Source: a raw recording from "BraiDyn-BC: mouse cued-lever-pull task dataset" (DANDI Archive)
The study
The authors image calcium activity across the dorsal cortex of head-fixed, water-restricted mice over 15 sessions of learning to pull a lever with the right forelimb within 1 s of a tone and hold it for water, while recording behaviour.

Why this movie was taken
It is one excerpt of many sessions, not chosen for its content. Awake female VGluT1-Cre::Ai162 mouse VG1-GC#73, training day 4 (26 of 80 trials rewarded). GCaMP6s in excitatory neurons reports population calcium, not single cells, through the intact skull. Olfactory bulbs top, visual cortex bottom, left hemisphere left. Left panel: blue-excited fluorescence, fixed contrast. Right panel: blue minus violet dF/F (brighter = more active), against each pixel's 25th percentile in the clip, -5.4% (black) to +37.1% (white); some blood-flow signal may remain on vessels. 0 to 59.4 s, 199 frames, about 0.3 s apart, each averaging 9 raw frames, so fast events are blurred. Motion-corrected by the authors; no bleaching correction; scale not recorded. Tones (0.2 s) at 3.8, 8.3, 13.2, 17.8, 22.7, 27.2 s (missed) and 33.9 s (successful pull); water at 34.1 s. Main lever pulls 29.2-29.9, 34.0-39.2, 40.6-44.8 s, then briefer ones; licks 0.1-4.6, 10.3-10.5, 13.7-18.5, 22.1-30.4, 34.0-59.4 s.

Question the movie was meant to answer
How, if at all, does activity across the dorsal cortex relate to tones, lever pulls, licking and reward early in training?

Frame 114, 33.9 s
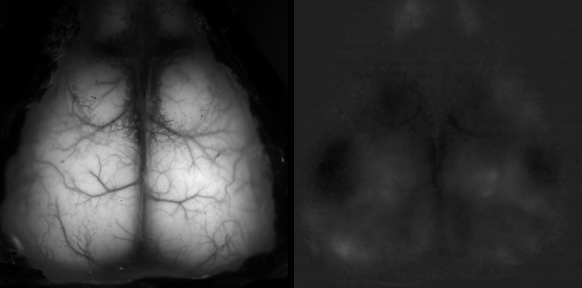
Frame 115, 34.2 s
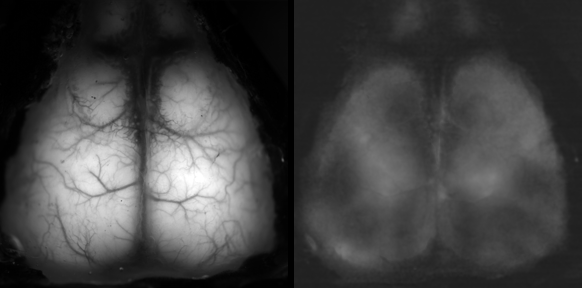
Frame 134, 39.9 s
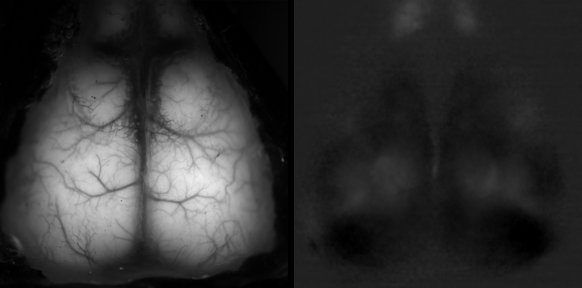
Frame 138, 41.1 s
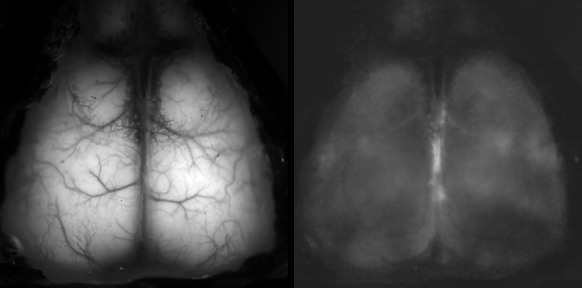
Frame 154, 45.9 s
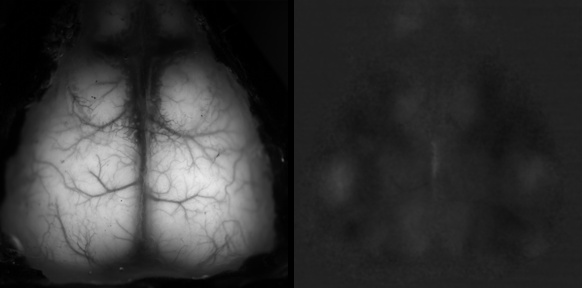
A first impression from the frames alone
Near-regular 2-3 s pulsing of cortex, with brief pulls on the same rhythm. Seen in the frames and notes: limb-orofacial peaks fall near 34.8, 37.8, 41.1, 44.1, 46.5, 48.6, 51.5, 54.3, 57.0 and 59.4 s. The listed brief pulls start at 46.1, 48.5, 51.1, 53.8, 56.8 and 59.4 s, so they are 2.4-3.0 s apart. Two of the cycles (34.8/37.8 s and within the 40.6-44.8 s pull) occur inside a single held pull, so lever onset alone does not set the pace. Earlier broad rises (0.3, 2.1, 4.5, 6.3 s, then about every 2 s) look similar without pulls. Inference: an internal slow arousal or excitability rhythm may gate when the mouse pulls. Alternatively, a repeated drinking, bracing or postural cycle may drive cortex. I picked the peaks by eye and omitted smaller ones (for example 42.0 s), so the regularity could be overstated.

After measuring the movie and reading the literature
Cortex level follows movement; no inner clock shown
After its one reward the mouse tugged the lever about every 2.6 seconds while limb and mouth cortex rose and fell; over the minute, cortical brightness followed how much the body moved, but we could not test single pulses well and nothing here shows an inner clock timing the tugs.

What cannot be tested comes first: whether a cortical phase sets pull times. That needs load, paw, face and pupil at full rate; here load is a 2 s mean, about as long as one cycle.

The pulses are there. Limb, orofacial and lateral frontal cortex peaks nine times between 34.8 and 57.0 s, by 4-18 points, also in blue-only light and without image shift. Rises occur inside 2 of 2 long holds, and 12 bursts precede any pull.

Near-regularity is not established. The chosen 34-59 s window beats simple noise, but the whole clip does not, phase-shuffled copies are as even (p = 0.17), and allowing for window choice gives p = 0.06 or 0.24 depending on the noise model. The last five pull intervals are even (CV 0.07), yet shuffling the clip's own intervals does as well in 7% of cases. A one-minute excerpt chosen in hindsight could have produced this appearance.

Movement tracks the overall cortical level. In 5 of 5 awake movies, from 3 mice, limb signal and load correlate 0.74-0.87, and best lags lie within 0.3 s of zero. In the main movie this holds before any pull (0.70). Peaks follow 56 of 72 pulls.

Three results count against reading each pulse as a movement bout. In the brief-pull stretch, 46-60 s, the correlation is 0.60 and not significant (p = 0.15). Load exceeds its neighbours in 14 of 21 bursts, against 47% expected. Only 4 of 12 no-pull bursts have above-median load, and the large 6.3 s burst has little. I therefore keep the movement account as the likeliest, about 65%, and as inference. Shared arousal, about 15%, would look the same.

An internal gate, about 12%, is not supported: best periods differ between movies, and 0 of 17 peaks in rec_16130722 occur away from pull onset or release. One movie, rec_16130730, does hold a real 4.5 s rhythm, with pulls about as far apart; that cannot say which leads. Cortex half-rises average 0.18-0.29 s after pull onset, within the blur of frames and indicator.

Each pull delays the next tone by 3-4 s, so long gaps are trimmed, without explaining the evenness.

The source paper describes movement-cortex synchrony in raw traces. Mitelut and colleagues reported 0.2-0.6 Hz fluctuations, phase-clustered pulls, and the caution that repeated pulls likely enforce oscillations. Little is left as new.

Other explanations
1. Internal slow rhythm gating pulls, about 12%. For: 12 bursts before any pull, 8 of them not in above-median load bins; in-hold rises 2 of 2; hand-picked windows beat AR(1); limb level about 0.6 s before pulls is below the clip median on average (mean percentile 0.33-0.47 in 5 movies), but decay of the previous burst gives that too; rec_16130730 has a real 4.5 s rhythm (0 of 400 surrogates). Against: window-corrected tests fail in the main movie; best periods differ (3.0, 3.3, 4.8, 4.5, 4.5 s); in rec_16130722 0 of 17 peaks >3 points fall away from a pull onset or release, though its windows cover about half the clip.
2. Shared arousal or neuromodulatory fluctuation driving both movement and cortex without setting pull times, about 15%; the load correlation cannot separate it.
3. Task timing alone, about 3%. A pull extends the 3-4 s wait, so tone-free runs cannot hold long gaps; but uniform intervals in that range give CV this low in about 1% or less.
4. Residual blood flow, motion or display, about 4%. Midline and olfactory bulb suggest some vessel signal; blue-only agreement, areal pattern and no shift argue against.
5. Epileptiform-like events, about 1% for the train; the authors report none in their animals.

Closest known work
PMC9671502 (Mitelut 2022, opened in passages), the nearest. Same: mice self-initiating lever pulls under wide-field calcium imaging; session-average pre-pull power peaks mostly 0.2-0.6 Hz, pulls at narrow slow-oscillation phases, and the warning that oscillations are likely enforced by repetitive recent pulls. Differs: uncued task, many sessions. Left as new here: only the example of in-hold rises and 2.4-3.0 s pulls in one clip of a cued task, too little to count as a finding.
PMC12307678 (source, opened): movement-cortex synchrony in raw traces; no description of the train.
PMC10592480 (opened in passages): bilateral cortical fluctuations at rest with minimal movement, lateral frontal power 0.1-6 Hz; no lever. It supports bursts without gross movement.
PMC5604087 (abstract only): interictal-like events in GCaMP6 mice; different form.
PMC12779545 (abstract only): movement-related activity brain-wide; electrophysiology.

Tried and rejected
Window-corrected rhythm test: fails in the main movie, finds rec_16130730, so it can detect a rhythm. Fixed whole-clip test: 0.30 in rec_16130722 and 0.37 in rec_16130730, none in main. Phase-randomised surrogates tested interval CV only, since they keep the spectrum. AR(2) null fitted to the same trace may absorb some real rhythm. Burst maps: no-pull/pull 0.48, pull/pull 0.48, hold/pull 0.62; no distinct types, small numbers. Correction to my first draft: I wrote that in-hold peaks were absent in other movies; with rises counted by their start they occur in 5 of 6 long holds. Possible averaging effects: 0.3 s frames lag and blur onsets; aliased breathing, licking or heartbeat would keep about a tenth or less of its amplitude (calculation, not measured). The 25th-percentile baseline and fixed scale shift levels, not timing. The 60 s excerpt and hindsight window can make chance spacing look regular, and may have done so.

